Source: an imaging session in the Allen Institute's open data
# When the mouse runs, deep visual cortex answers each picture twice

For half an hour, a mouse sat almost still and reported changes in a stream of pictures. Then it began to run, and the excitatory neurons deep in its primary visual cortex changed how they worked. Their responses to the pictures roughly doubled. A second wave of activity, faint until then, filled the grey gap after each picture and carried its identity in a different pattern of cells. Both waves collapsed within about a second when the mouse halted from a sprint, although its pupil stayed wide.

The stronger signal did not bring better performance. At its fastest the mouse let 63 of 67 picture changes pass unreported, while its cortical cells distinguished the new picture every time. In this animal the running gain persisted whether or not the signal was put to use, although changes that the mouse reported did evoke larger responses.

## The circuit and the experiment

Primary visual cortex (V1) receives the retinal image through the thalamus. Its excitatory neurons each prefer particular local patterns, and their output also depends on local inhibition and on inputs that report the animal's state. The 209 cells described here lay in one plane 375 µm below the surface, in a four-month-old male mouse. That depth probably corresponds to upper layer 5, near the border with layer 4. Layer 5 is a main source of cortical output, but the layer and the targets of these particular cells were not verified.

The cells carried the calcium indicator GCaMP6f and were imaged 31 times a second. "Activity" below means the summed size of their detected calcium events, an indirect measure that favours bursts of spikes and retains some glow from surrounding fibres. "Fluorescence" means the continuous signal, with that glow subtracted. Ranges in brackets are 95% intervals within this session.

The task was the Allen Institute's standard one, with the mouse head-fixed on a freely turning wheel. One of eight natural pictures flashed for 0.25 s, followed by 0.5 s of grey, and repeated until another picture replaced it. A lick after a change earned water, and a premature lick postponed the change. A few flashes were omitted. Grey screen preceded and followed the hour, and a short film closed the session. The mouse had met these pictures in four earlier sessions, so they were recently learned but no longer new.

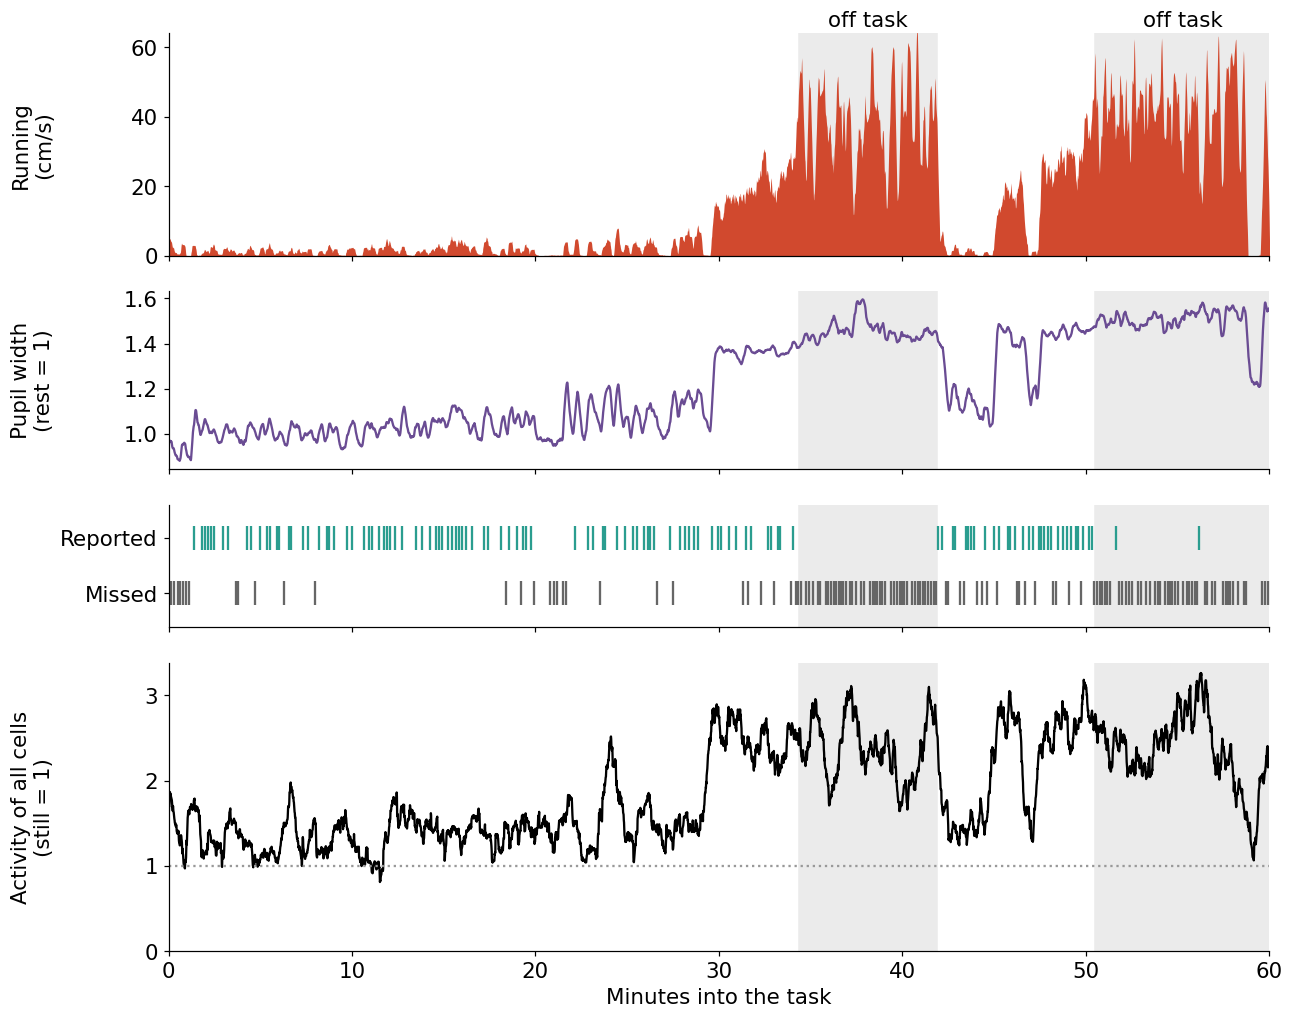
The mouse supplied its own experiment. In the first 30 minutes it only fidgeted, and it reported 75 of 98 changes, with a typical lick delay of about 0.4 s. It also licked prematurely, at about one repeated flash in six. It then ran with increasing speed, quit the task, stopped and resumed work, and sped up and quit again. In the two off-task stretches, shaded above, it reported 2 of 91 changes. Because stillness returned late in the hour, and because the mouse ran both on and off task, movement can be partly separated from elapsed time and from engagement. In the figure, an activity of 1 is the level during complete stillness; fidgets and picture changes lift the first half-hour somewhat above it.

## Running amplifies a sparse code and preserves its preferences

While a picture was on the screen, the population was 2.3 times as active (2.2–2.5) during running, above 10 cm/s, as during stillness, below 1 cm/s. Fluorescence gave a similar factor of 2.2. A more conservative comparison, using only repeated pictures and the speed just before each flash, gave 1.8. Over picture and gap together, running significantly raised the activity of 114 cells (55%) and lowered that of 5 to 14, depending on the test.

Cells with a strong onset response, a reliable fluorescence rise of at least 5% to some picture, numbered 37 in stillness and 93 during running. The code nevertheless stayed sparse. Of those 93 cells, 66 responded strongly to just one of the eight pictures, and only about 3% of all cells produced a detectable event on an average running flash. Cells that were selective in both states kept their preferences, with a median correlation of 0.94 between the two.

A single flash therefore became much more informative. A simple linear readout of the population, tested on separate trials, named the picture on 64% of still flashes and 95% of running flashes, where chance is 12.5%. With fluorescence, which retains smaller signals, the figures were 82% and almost 100%. The surrounding glow alone did nearly as well, so this information was not confined to the cell bodies.

The gain was not proportional to speed. It was already 1.9 at 1–5 cm/s (1.3 going by the speed before the flash), peaked near 2.5 at 15–30 cm/s, and eased to 2.0 above 50 cm/s. Nor was it a slow drift, since still periods late in the hour gave the same population response as early ones (ratio 1.06). It remained between 2.2 and 2.5 among flashes with similar eye position, with similar brain movement, or without licking.

Without a picture, the effect of running was less clear. It raised activity 1.8-fold during omitted flashes, but only 1.1-fold (0.9–1.5) on the final grey screen, where the cells were already more than twice as active at rest as on the opening one. In other work, running boosted upper-layer excitatory cells almost as much on a grey screen as with patterns, and little in darkness (Pakan et al., 2016, eLife). The gain may therefore not require a picture. Part of it may be inherited, because running also enlarges thalamic responses (Aydın et al., 2018, Nature Communications).

## A second wave follows the picture's disappearance

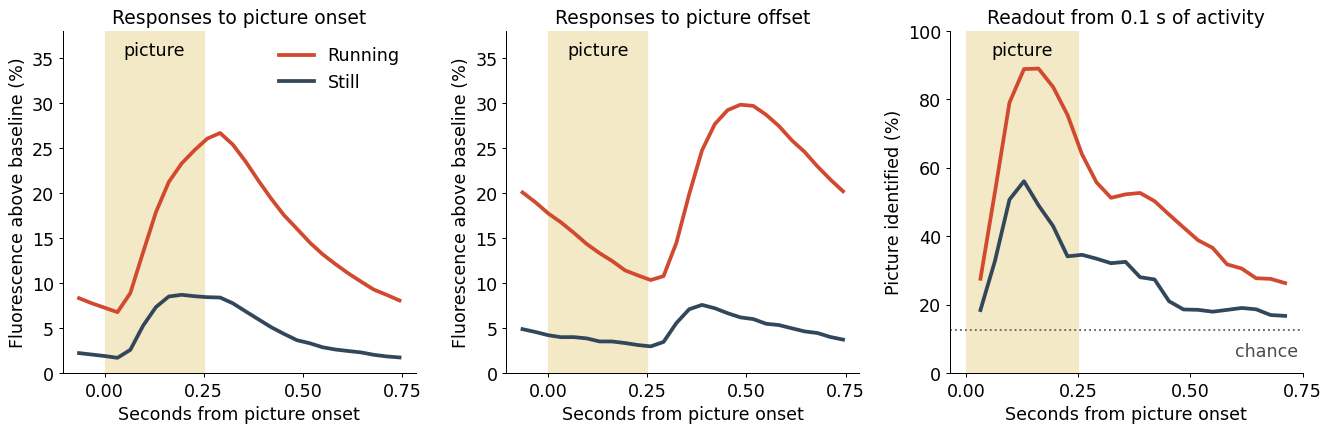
Some cells stayed quiet during a picture and fired once it had gone. During running, 26 cells (12%) had a strong offset response, by the same 5% standard. During stillness only 4 did. Running enlarged offset responses 5.6-fold (5.0–6.5), compared with 2.7-fold (2.5–2.8) for onset responses selected in the same way. Going by the speed before the flash, the factors were 4.1 and 2.4. Across the whole population, activity in the gap rose 3.4-fold, against 2.3-fold during the picture. The high starting level of the running trace in the middle panel is mostly calcium left over from the previous gap.

The timing suggests a response to the disappearance itself. Offset responses reached half their height a median of 135 ms after the picture vanished, much as onset responses did 127 ms after it appeared. Both figures include the lag of the indicator. All flashes had the same length, however, so a long fixed delay from onset cannot be excluded.

These cells were not just resuming a background rate that the picture had interrupted. After an effective picture they were eight to ten times as active as during running in front of a steady grey screen. They were also selective: 20 of the 26 responded strongly after only one picture. Eleven also had a strong onset response to some other picture.

Gap activity alone identified the preceding picture on 64% of running flashes and 35% of still flashes. It was not simply a lingering copy of the first wave. A readout fitted to activity during the picture, 95% correct there, scored only about 25% in the gap. When the next flash was omitted during running, the picture remained weakly identifiable 0.75–1 s after it had vanished (26% of 56 occasions), and was no longer reliably so after that.

The likeliest explanation is that the return to grey is itself a patterned stimulus. Every dark patch brightens and every bright patch darkens, so cells that prefer something like the picture's negative should respond. Rebound from inhibition could contribute. If such inputs sit just below spike threshold at rest, a modest rise in excitability would reveal them, which could explain their larger gain without any dedicated circuit. These mechanisms are guesses.

There are related observations. Much briefer flashes evoke a late, stimulus-selective depolarisation in upper-layer V1 cells, although that response tends to reactivate the cells that responded first (Funayama et al., 2015, PLoS Biology). Running also reduces the dip in firing that follows a stimulus (Horrocks et al., 2024, Nature Communications). The second wave here might look like a memory that bridges the gap, but the behaviour argues against its being needed. The mouse performed well in the first half-hour, when the wave was weak, and the wave stayed strong after the mouse had quit.

## The gain ends with movement, while suppression outlasts it

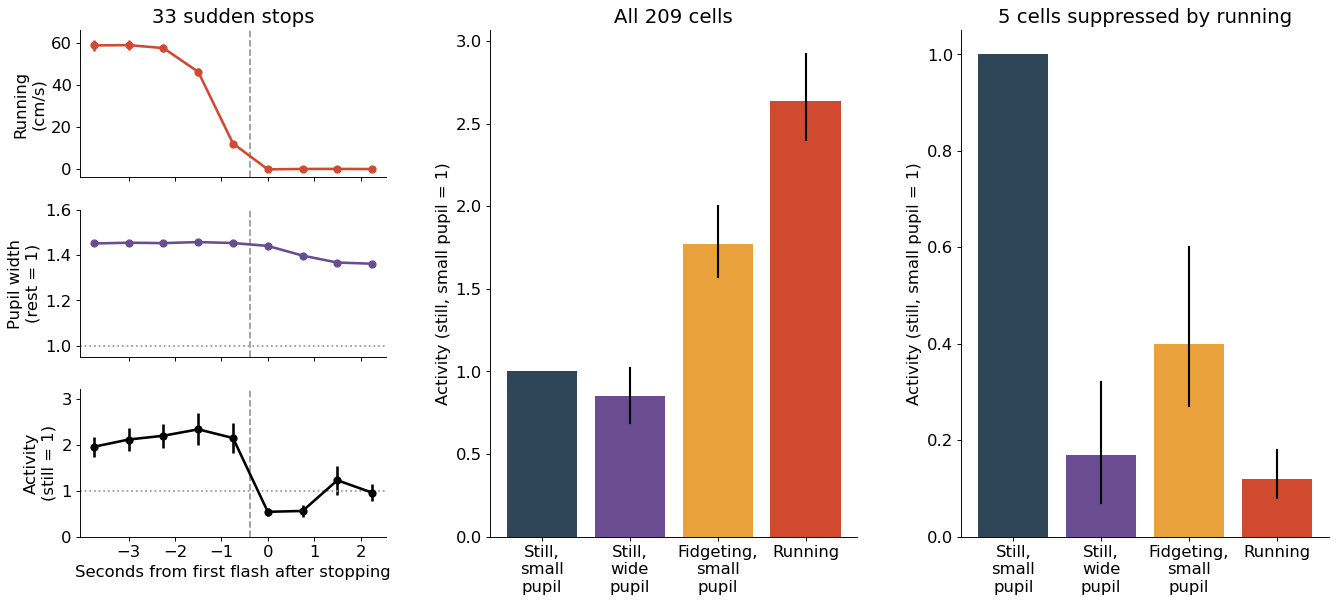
Running widened the pupil by about 46%, so general arousal is an obvious rival explanation. The mouse's abrupt pauses, which typically lasted about 3 s and nearly all fell in the off-task stretches, help to separate the two. Across 33 sudden stops, population activity fell from about 2.2 times the still level to about half the still level on the first two flashes after the wheel halted. The pupil had narrowed by only about 3% at that point. Activity then settled near the ordinary still level, which fluorescence reached with little undershoot.

The gain was likewise absent over all 199 still flashes on which the pupil remained nearly as wide as in running. Over the whole cycle of picture and gap, the population then gave 0.85 times (0.7–1.0) its activity in ordinary stillness, whereas fidgeting with a small pupil gave 1.8 times and running 2.6 times. A wide pupil, and the extra light it admits, was therefore not enough to produce the gain.

The five most clearly suppressed cells behaved differently. Their pooled activity fell to 12% of its resting level during running, and it stayed low, at 17%, during the wide-pupil pauses. It returned when the mouse settled. These cells did not simply follow the pupil, however, because fidgeting with a small pupil also cut their activity, to 40%. One cell supplied about 70% of the group's resting activity, and the other four showed the same pattern more weakly.

A reasonable guess is that two influences reach this depth: a fast one tied to movement, which amplifies visual responses in most cells, and a slower one, either arousal or an after-effect of movement, which holds a few cells down. The pupil lags behind the brain's state, so a fast arousal signal that ends with each stop remains possible. A popular account of the fast gain is that VIP interneurons release excitatory cells from inhibition, but Pakan and colleagues found that all three major interneuron classes become more active with running during vision. No interneurons were recorded here.

## The cells keep signalling after the mouse has quit

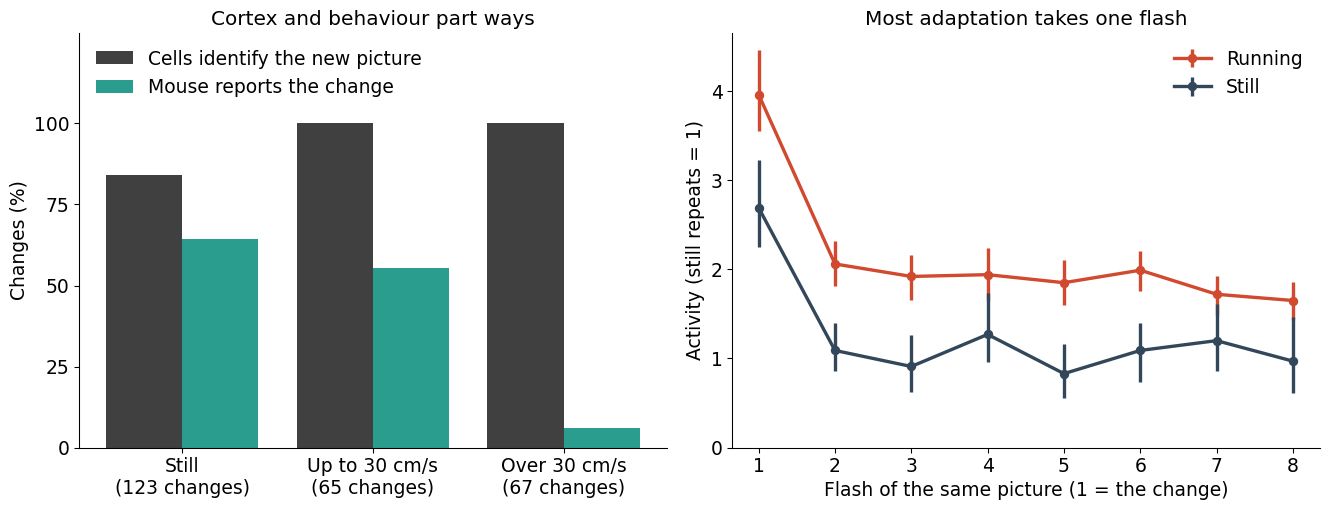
The mouse reported 64% of changes when still, 55% when moving at up to 30 cm/s, and 6% when running faster. The population identified the new picture on 84%, 100% and 100% of the same changes. That includes all 80 changes missed during running. Even in stillness, the picture was identified about equally well on reported and missed changes.

Engagement added almost nothing to the average running response. Activity during on-task running was 1.03 times (0.94–1.12) that during the faster off-task running, and picture identification was 95% in both. The cells also continued to mark changes in the off-task stretches, though less strongly. A new picture there evoked about twice the activity of a repeated one, against 2.7 times during on-task running.

Responses to changes also tracked the outcome. Reported changes evoked more activity than missed ones, by a factor of 2.0 in stillness and 1.3 during running (1.4 and 1.1 in fluorescence). In stillness the difference was clear only after the first 150 ms, as the lick approached, and may reflect the start of movement or feedback about the decision. During running, where most misses were off task, it was already present in the first 150 ms, although not reliably in fluorescence.

Because the picture was still so well represented, the failures during fast running probably arose mainly beyond this population, in the decision to act. Running need not have caused them. Of the 67 fast changes, 61 fell in the off-task stretches, where the mouse also missed all 16 changes that came while it was still. A mouse that has lost interest in water may simply be free to run, and licking itself requires slowing down.

## Most adaptation takes one flash and does not build over the hour

A new picture evoked 2.7 times the activity of a well-repeated one in stillness (1.8 when the mouse did not report it), and 2.2 times during running. By the second flash, 0.75 s later, the ratios were already down to 1.1 and 1.2, as the right panel above shows. Fluorescence gave a smaller first-flash advantage, 1.7 and 1.3, and a more gradual decline.

The strongest responses adapted least. During running, the top 5% of cell–picture combinations were 1.8 times as active on a change as on a repeat, and all the others 3.1 times. The share of cells with a detectable event rose from 2–3% to about 8%. Much of this apparent recruitment probably came from the surrounding fibres, whose response doubled at a change. Counting only the picture-specific part of each cell's fluorescence, the strongest combinations did not adapt at all, and the others were about 1.25 times as large on a change. A change thus modestly strengthened a fringe of weakly driven cells around a stable core. Offset responses showed no first-flash advantage.

An omitted flash did not significantly excite any cell above its level in the preceding gap. The next picture, however, evoked 1.7 times the usual activity in stillness and 1.4 times during running. This fits a process that is depleted by one flash and partly recovers during a longer gap. Depressing synapses have been proposed as the short-term memory for this very task (Hu et al., 2021, PLoS Computational Biology). These results are compatible with that idea but do not test it.

Over the hour, in contrast, the picture responses were steady. Responses to repeated pictures in stillness stayed within about 10% of their mean across the first six five-minute periods. Late running responses were 1.01 times the early ones, and cells kept their picture preferences between the two (median correlation 0.94). The apparent doubling of responsiveness across this session is explained by the mouse's running.

## Neighbours share little, and quiet cells are still visual

Cells 20–80 µm apart were barely more alike in picture preference than cells more than 160 µm apart, with correlations of 0.04 and 0.01. That small difference was no longer reliable after stricter removal of background glow. Neither gap preferences nor the effect of running formed detectable clusters. Trial-to-trial fluctuations were shared slightly more by near than by distant cells, 0.042 against 0.025 in stillness, and these values fell to 0.014 and 0.007 during running. In fluorescence the still values were only a third as large, but running halved even those. Running thus made the cells both more responsive and more independent, probably by quieting slow fluctuations common to the whole network.

Ninety-nine cells had no strong onset or offset response to any picture in either state, although most had weak ones. Yet 88 of them followed the closing film more consistently than chance, and 31 did so with a correlation above 0.3 between repeats. Their quietness in the task most likely means that eight pictures sample too little of the visual world to find what they prefer.

## How far this goes

This is one plane in one mouse, and the animal chose when to run. Nearly all the running fell in the second half of the hour, so the late pauses carry much of the argument against drift. Calcium signals exaggerate bursts and hide inhibition in cells that are already silent, which means that the gains are not ratios of spike rates and that suppressed cells are probably undercounted. Whether the second wave is special to this depth, or to recently learned pictures, needs other sessions. Within this one, what the cells conveyed about a picture, and for how long after it vanished, depended far more on whether the mouse was moving than on whether it was doing the task.

